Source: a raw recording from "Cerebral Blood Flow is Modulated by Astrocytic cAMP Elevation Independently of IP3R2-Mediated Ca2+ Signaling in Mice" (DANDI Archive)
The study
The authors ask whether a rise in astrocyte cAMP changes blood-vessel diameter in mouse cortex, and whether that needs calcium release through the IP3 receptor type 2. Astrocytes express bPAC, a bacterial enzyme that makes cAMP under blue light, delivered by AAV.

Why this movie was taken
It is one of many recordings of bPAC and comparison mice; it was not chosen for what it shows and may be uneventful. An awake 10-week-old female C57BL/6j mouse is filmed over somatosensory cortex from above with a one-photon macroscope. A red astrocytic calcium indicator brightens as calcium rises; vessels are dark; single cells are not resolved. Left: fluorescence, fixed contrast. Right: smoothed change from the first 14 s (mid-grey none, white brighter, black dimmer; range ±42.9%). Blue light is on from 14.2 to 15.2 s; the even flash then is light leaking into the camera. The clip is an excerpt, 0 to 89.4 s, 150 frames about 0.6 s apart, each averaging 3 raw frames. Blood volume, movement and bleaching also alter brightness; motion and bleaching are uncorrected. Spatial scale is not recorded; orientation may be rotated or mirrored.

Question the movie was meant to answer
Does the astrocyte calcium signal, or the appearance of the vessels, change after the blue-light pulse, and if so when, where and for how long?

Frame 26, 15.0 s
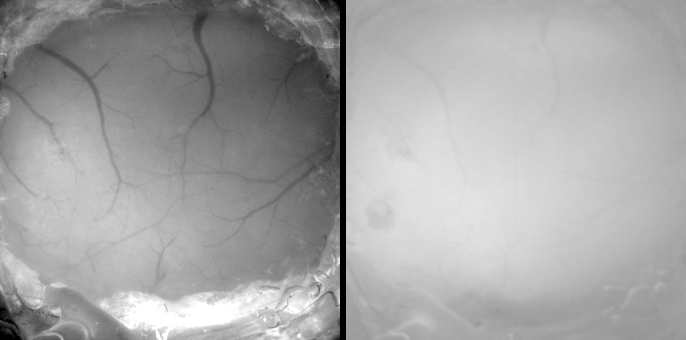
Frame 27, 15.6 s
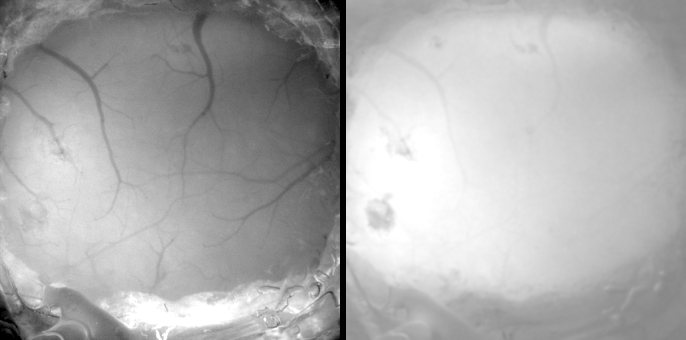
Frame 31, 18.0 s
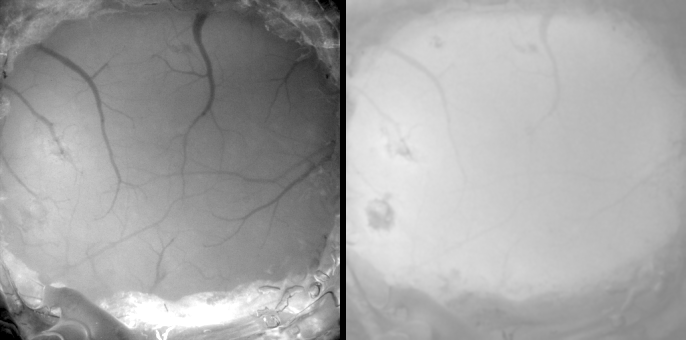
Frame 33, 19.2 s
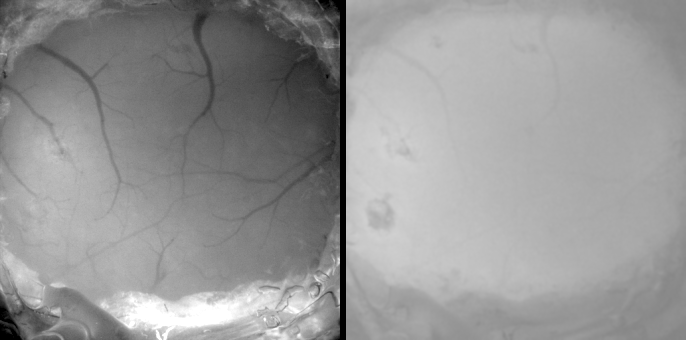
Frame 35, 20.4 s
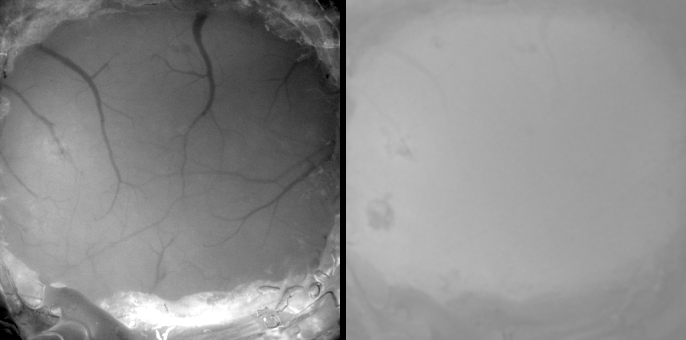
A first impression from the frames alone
Cortex-wide astrocyte signal surge just after the blue pulse, peaking about a second after the light ends and then clearing together. Seen: the cortex outgrows the leak by 15.0 s, keeps brightening at 15.6 s when the light should be off, peaks near 16.2 s and dims without a front to about 5-13% above reference by 23.4 s. Bone hardly follows. Inference: bPAC-made cAMP probably leads to calcium release or entry within about 1-2 s, and calcium then falls although bPAC may still be active. That suggests a response to the rise in cAMP or an adapting release step rather than calcium following cAMP level. Startle-driven noradrenaline and light-induced brightening of the red indicator remain alternatives. This is the expected type of event, so the speed and rapid decay are the notable parts.

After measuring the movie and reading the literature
Astrocyte calcium surge after a blue-light pulse
In five of five recordings from three mice whose cortical astrocytes carry a light-driven cAMP-making enzyme, a second of blue light was followed by a surge of the astrocyte calcium signal across the imaged cortex that peaked within about two seconds and mostly faded within ten, while the single control recording showed none.

What could not be tested comes first: no cAMP sensor, IP3R2 knockout, adrenergic block or second control was available, so cause and mechanism are inferred.

The surge itself is real. With raw brightness recovered from the unclipped left panel, cortex goes from -0.6% at 13.8 s to 33% at 15.6 s, when the leak has ended, and 37% at 16.2 s, then falls to 8-10% by 23-25 s. No other stretch of this movie rises by more than 6.7% over the same lag. Peaks fall within half a second everywhere, too fast to resolve a front. Drift and repeated frames were checked and not found. Bright bone does follow, at 0.43 of the cortical gain in counts, as in spontaneous events, so it carries glare from cortex.

The surge occurs in 5 of 5 bPAC recordings from 3 mice, each larger than any other rise in its movie, though in mouse 129 only modestly (22% against 16%). It is absent in 1 of 1 control, which received a similar dose judged by rim leak. That control was pulsed as a spontaneous transient fell; the fall matches a later one in the same movie, so no response of this size is hidden in it.

The best explanation, at 72%, is that light acting on bPAC triggers astrocyte calcium. Indicator photoactivation fits poorly, since R-GECO1 relaxes in 0.6-1.0 s and these signals decay with tau 1.9-3.2 s, but the indicator is not named. Startle is the serious rival: awake control mice in a related study dilated their arterioles to such light. The evoked map is steeper than spontaneous events in the main mouse, but not in 053, and in 129 a spontaneous transient matches the evoked one in size and gradient. One control cannot exclude startle.

The reader's second inference, that calcium follows the rise in cAMP or adapts, is not supported. The fast part lasts about as long as spontaneous transients. Yet the main movie also keeps a tail of 7.5% at 30-45 s, so a slower component may exist; bleaching and indicator effects are alternatives.

The nearest paper opened shows a light-driven Gs receptor raising calcium in cultured astrocytes through adenylate cyclase; olfactory bulb astrocytes offer a counter-example. The source paper could not be found, but its title and design make it very likely that it plots this response. What remains new is small: the awake, cortex-wide time course, probably already in the source.

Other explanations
1) Startle or seeing the light, with noradrenaline: about 16%. For: in awake control mice a related study attributed LED-evoked dilation to visual sensing and startle; air puff gives astrocyte calcium without detectable cAMP; 129's evoked map equals its spontaneous one. Against: 0 of 1 control responded, 5 of 5 bPAC recordings did. One control that happened not to startle would fit this rival.
2) Photoactivation of the red indicator as the main cause: about 7%; a partial share, including in the slow tail, is not excluded. For: R-GECO1 brightens about 2-fold after 488 nm; the indicator used here is not named. Against: R-GECO1 transients relax with 0.56-1.01 s constants against 1.9-3.2 s here; rise after light-off; no step in the control, if it has the same indicator.
3) Light leak: real in frames 25-26, excluded as cause of the later signal; in the control it ends by frame 27.
4) Blood volume, movement, illumination, other: about 5%. No drift; more blood would usually darken the image (established knowledge). Glare blurs the spatial extent.
5) ATP release or neurons downstream of bPAC: compatible with the main explanation, not separable here.

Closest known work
PMC4169180 (passages opened), the nearest: light-driven Gs receptor optoβ2AR raises calcium in cultured astrocytes, blocked by adenylate cyclase and PLC inhibitors, mostly via autocrine ATP. Same: light, cyclase signalling, astrocyte calcium. Left as new: awake cortex, a cyclase instead of a receptor, and the time course; probably all in the source paper.
PMC10487464 (passages opened): Gq-coupled Optoα1AR, LED; calcium rises; awake controls dilate to the light. Differs: Gq, not cAMP.
PMC6981284 (passages opened): noradrenaline, astrocyte calcium and cAMP; air puff gives calcium without cAMP. Differs: cAMP not imposed.
PMC13355343 (passages opened): β receptors gave cAMP but not calcium in olfactory bulb astrocytes; a counter-example.
PMC12554215 (passages opened): DdPAC in cortical astrocytes, haemodynamic increases, IP3R2-independent LTP; no calcium trace in the passages read.
PMC3586699 (passages opened): R-GECO1 blue-light photoactivation, the artefact precedent.
PMC13360413 (passages opened): bPAC with a cAMP sensor in HEK293T cells; no astrocyte test in the passages read.

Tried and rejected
Propagating front: none resolvable. Bone as independent control: rejected, carries glare. Spatial gradient against arousal: favours a light effect in the main mouse, fails in 129 and 053. 'Rapid decay means adaptation': rejected as untested. 'The control hides a response inside its falling transient': rejected, the fall matches another one. 'Wholly an ordinary-shaped event': not kept, because of the tail.
Processing: averaging 3 raw frames and the 0.6 s step blur onset and the end of the leak but cannot make a rise lasting seconds; the excerpt supplies a 14 s baseline; 8-bit conversion does not clip the main cortex. Bright clipped cortex was left out of 053 (41% of the box), 136 (32%), 129 (19%) and 054 (15%), so their amplitudes are approximate. Bleaching is uncorrected and slightly distorts the tail.

